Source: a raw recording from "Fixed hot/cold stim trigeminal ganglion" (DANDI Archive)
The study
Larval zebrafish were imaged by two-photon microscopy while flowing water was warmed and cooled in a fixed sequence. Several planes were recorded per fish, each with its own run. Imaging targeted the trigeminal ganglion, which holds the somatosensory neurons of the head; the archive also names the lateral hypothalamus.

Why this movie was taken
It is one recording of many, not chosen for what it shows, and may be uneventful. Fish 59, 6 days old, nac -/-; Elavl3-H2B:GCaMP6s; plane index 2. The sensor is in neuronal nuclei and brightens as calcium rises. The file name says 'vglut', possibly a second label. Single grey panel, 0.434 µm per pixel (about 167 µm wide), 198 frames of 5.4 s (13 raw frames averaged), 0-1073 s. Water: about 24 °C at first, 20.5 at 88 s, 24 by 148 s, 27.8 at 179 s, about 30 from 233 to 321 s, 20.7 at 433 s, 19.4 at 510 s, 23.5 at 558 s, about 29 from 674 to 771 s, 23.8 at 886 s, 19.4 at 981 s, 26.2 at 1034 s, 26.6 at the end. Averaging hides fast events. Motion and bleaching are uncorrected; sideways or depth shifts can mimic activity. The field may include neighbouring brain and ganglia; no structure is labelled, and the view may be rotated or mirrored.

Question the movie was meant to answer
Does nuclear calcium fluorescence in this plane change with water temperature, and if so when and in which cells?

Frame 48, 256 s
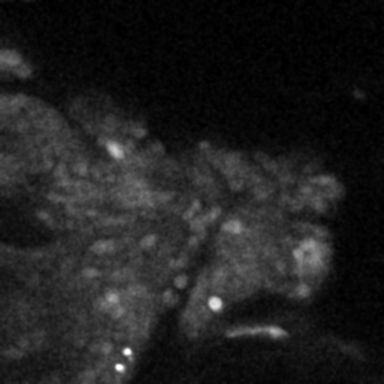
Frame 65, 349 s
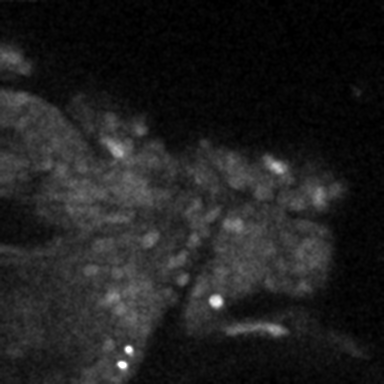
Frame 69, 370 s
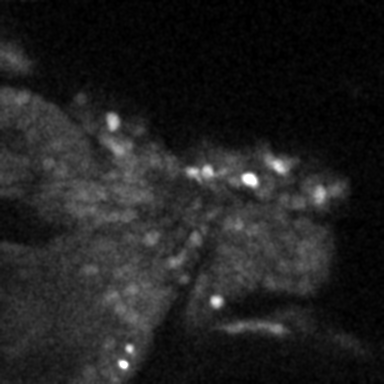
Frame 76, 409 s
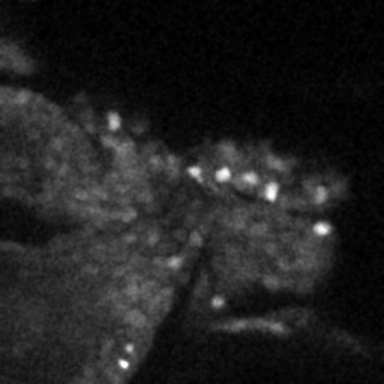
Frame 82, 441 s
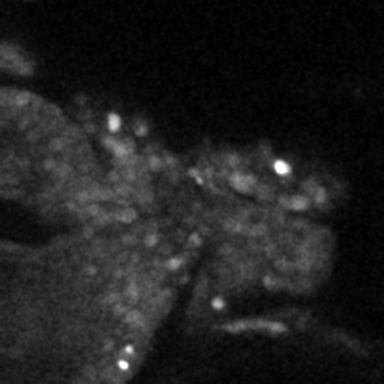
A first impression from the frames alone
A neuronal ring fires collective, warming-gated bouts on all three warmings instead of following temperature. Seen: the ring's nuclei brighten together at 158 s and repeatedly to 321 s, again at 637-763 s, 1019-1029 s and weakly at 1073 s, with real silences in steady 29-30 °C water. The ring is almost silent during both long coolings, even at the 25-26 °C where it fires on warming. Bouts start and stop while nearby nuclei keep the same focus (283/289/294 s). Inference: warmth or rising temperature gates a shared drive. One source the notes did not weigh for the ring is movement. Warming generally makes larvae swim more, so bouts in a lateral line or statoacoustic ganglion could be self-motion feedback, with no thermosensation in these cells. Flow pulses from the heater remain a rival. The notes report similar bouts in other planes of this fish, which makes chance unlikely.

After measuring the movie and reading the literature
Head ganglion cells burst together in warm water
In six recordings from three zebrafish larvae, a tight cluster of cells in a sensory ganglion beside the hindbrain flashed together, with 79 of 83 flashes in water warmer than about 24.4 °C; in two of the fish the flashes usually came with a tiny head movement, which suggests, but does not prove, that the cells sense motion or flow and not heat.

First, what is missing: no tail, pump or heater record, paralysed control or anatomical label exists here, so the cause of this activity is untested.

What is seen is clear. Beside the trigeminal ganglion lies a dense extracerebral mass, probably the anterior lateral line ganglion (inferred from position). At its outer end a ring of nuclei lights up as a unit, in 23 frames against a maximum of 5 in 300 control patches. Ring points and two satellites correlate at r 0.76-0.95. Bouts usually last one 5.4 s frame and separate cleanly from silence at 29-30 °C.

Focus drifts with temperature and could have faked this. In frames with matching focus, bouts occurred in 0 of 28 cold and 22 of 65 warm frames. Over six movies and three fish, a local focus measure gives 2 of 378 cold and 70 of 578 warm frames. Of 83 bout onsets, 79 lay above 24.4 °C. The exceptions matter: fish 60 fired strongly while cooling at about 20 °C.

Warmth alone is not the whole story. In-focus warm frames with falling temperature held bouts in 9 of 215, against 61 of 363 when steady or rising. That supports the first reader, though temperatures were not matched, and rate of change was not significant in any single movie.

What drives it? In fish 59, 46 of 54 bouts, and in fish 60, 15 of 18, came with a small shift of hindbrain tissue in one direction. The mean shift in the main movie, about 0.07 µm, is too small to make the ring brighten. But fish 98 showed 3 of 7, plane z4 was not significant, and unsigned shift size was not significant in four of six movies. Large shifts were not sufficient either: 20 of 43 in the first warm block carried a bout and 0 of 18 in the cold block. Either many are noise, or warmth gates the response. Bout times coincide between runs slightly more than jitter allows (p=0.006 and 0.009), hinting at pulses locked to the protocol, but only 3 of 15 run pairs carry this.

Best account: mechanosensory afferents excited by the fish's movement or by flow pulses (about 60% together). Warm-gated central or efferent synchrony and direct heat sensing remain.

Frame averaging hides burst length and order but cannot create a local ring. The nearest paper opened shows flow responses of two anterior lateral line cells in paralysed larvae; a compact group bursting together in warm water is what is left as new. The dataset record mentions none of this. It is a new case of a known kind, and a caution for temperature imaging with flowing water.

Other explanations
1. Flow or heater pulses, about 28% (part of the mechanical total). For: bout frames coincide between separate runs beyond ±3 frame jitter (within fish 59 23 vs 13.7, p=0.006; fish 59 vs 60 17 vs 9.9, p=0.009); same shift direction in two fish; fewer bouts on falling temperature. Against: only 3 of 15 run pairs are individually above jitter; fish 98 vs the rest p=0.13; the shifts themselves show no clear cross-run peak at lag 0.
2. Warm-gated intrinsic or efferent synchrony, or warmth-gated mechanosensitivity, about 22%. For: uniform recruitment; 0 of 18 cold shifts with a bout. Against: signed displacement lock in 4 of 6 movies.
3. Direct thermosensation, about 13%. For: 79 of 83 onsets warm. Against: brief bouts with silences at constant 29-30 °C; cold exceptions (main 960 s; fish 60 at 73 s, 20.4 °C).
4. Focus or motion artefact, about 4%. Against: single-frame rises up to 177% in the ring while hindbrain shifts about 0.07 µm on average, and 2 of 378 in-focus cold frames. For: a small residual change in far tissue at bouts in main (1.02 vs 1.00, p=0.018), z5 (p=0.04) and fish 60 (1.17 vs 1.02, p<0.001).
5. Chance, under 1%.
Averaging and smoothing: the 13-frame average cannot create a local ring signal, but it hides burst duration and whether the shift comes before or after the bout. The 1.2 px smoothing can inflate correlation between touching nuclei, but not with satellites about 30 px or more from the ring centre.

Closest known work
Nearest opened: PMC10423815, Physiological responses of mechanosensory systems in the head of larval zebrafish. Same: calcium imaging of anterior lateral line and trigeminal ganglia side by side, touch and flow responses, unexplained spontaneous trigeminal transients. Differs: paralysed larvae, two flow-responsive anterior lateral line cells, no temperature stimulus, no collective bursts. Left as new: a compact group bursting together nearly only in warm water.
PMC6947483 (opened): fictive swimming suppresses lateral line output, mostly of forward-motion cells. Same: motion and lateral line linked. Differs: posterior line, suppression and not bursts.
PMC9246366 (opened in passages): afferents inhibited in fictive swimming; cites Odstrcil et al. 2022 on reafferent mechanosensation in larval zebrafish, probably the closest in kind but not read.
PMC11839093 (opened in passages): single-neuromast optogenetics; no warm-gated bursts in the passages read.
PMC5985529 (attempted): not available.

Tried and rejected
- Whole-field registration gave displacement at bouts in 6 of 6 movies, but includes the ring and may be biased. On far tissue the unsigned effect held only in z4 and fish 60. The signed far-tissue shift held in 5 of 6, the stricter hindbrain-only one in 4 of 6.
- First displacement script failed.
- Image sharpness as a movement marker: no effect except fish 60, p=0.04.
- Heater period: none found in pooled events.
- Cross-run coincidence of the shift itself: no clear lag-0 peak.
- Bout confined to the ring: true in main and z4; in z0 and fish 60 distant tissue correlates with the bouts (r 0.43, 0.53).
- My first draft dismissed the quiet cooling phase and misquoted the main-movie shifts; corrected: 5 of 8 large warm shifts in main carry a bout, 3 do not.

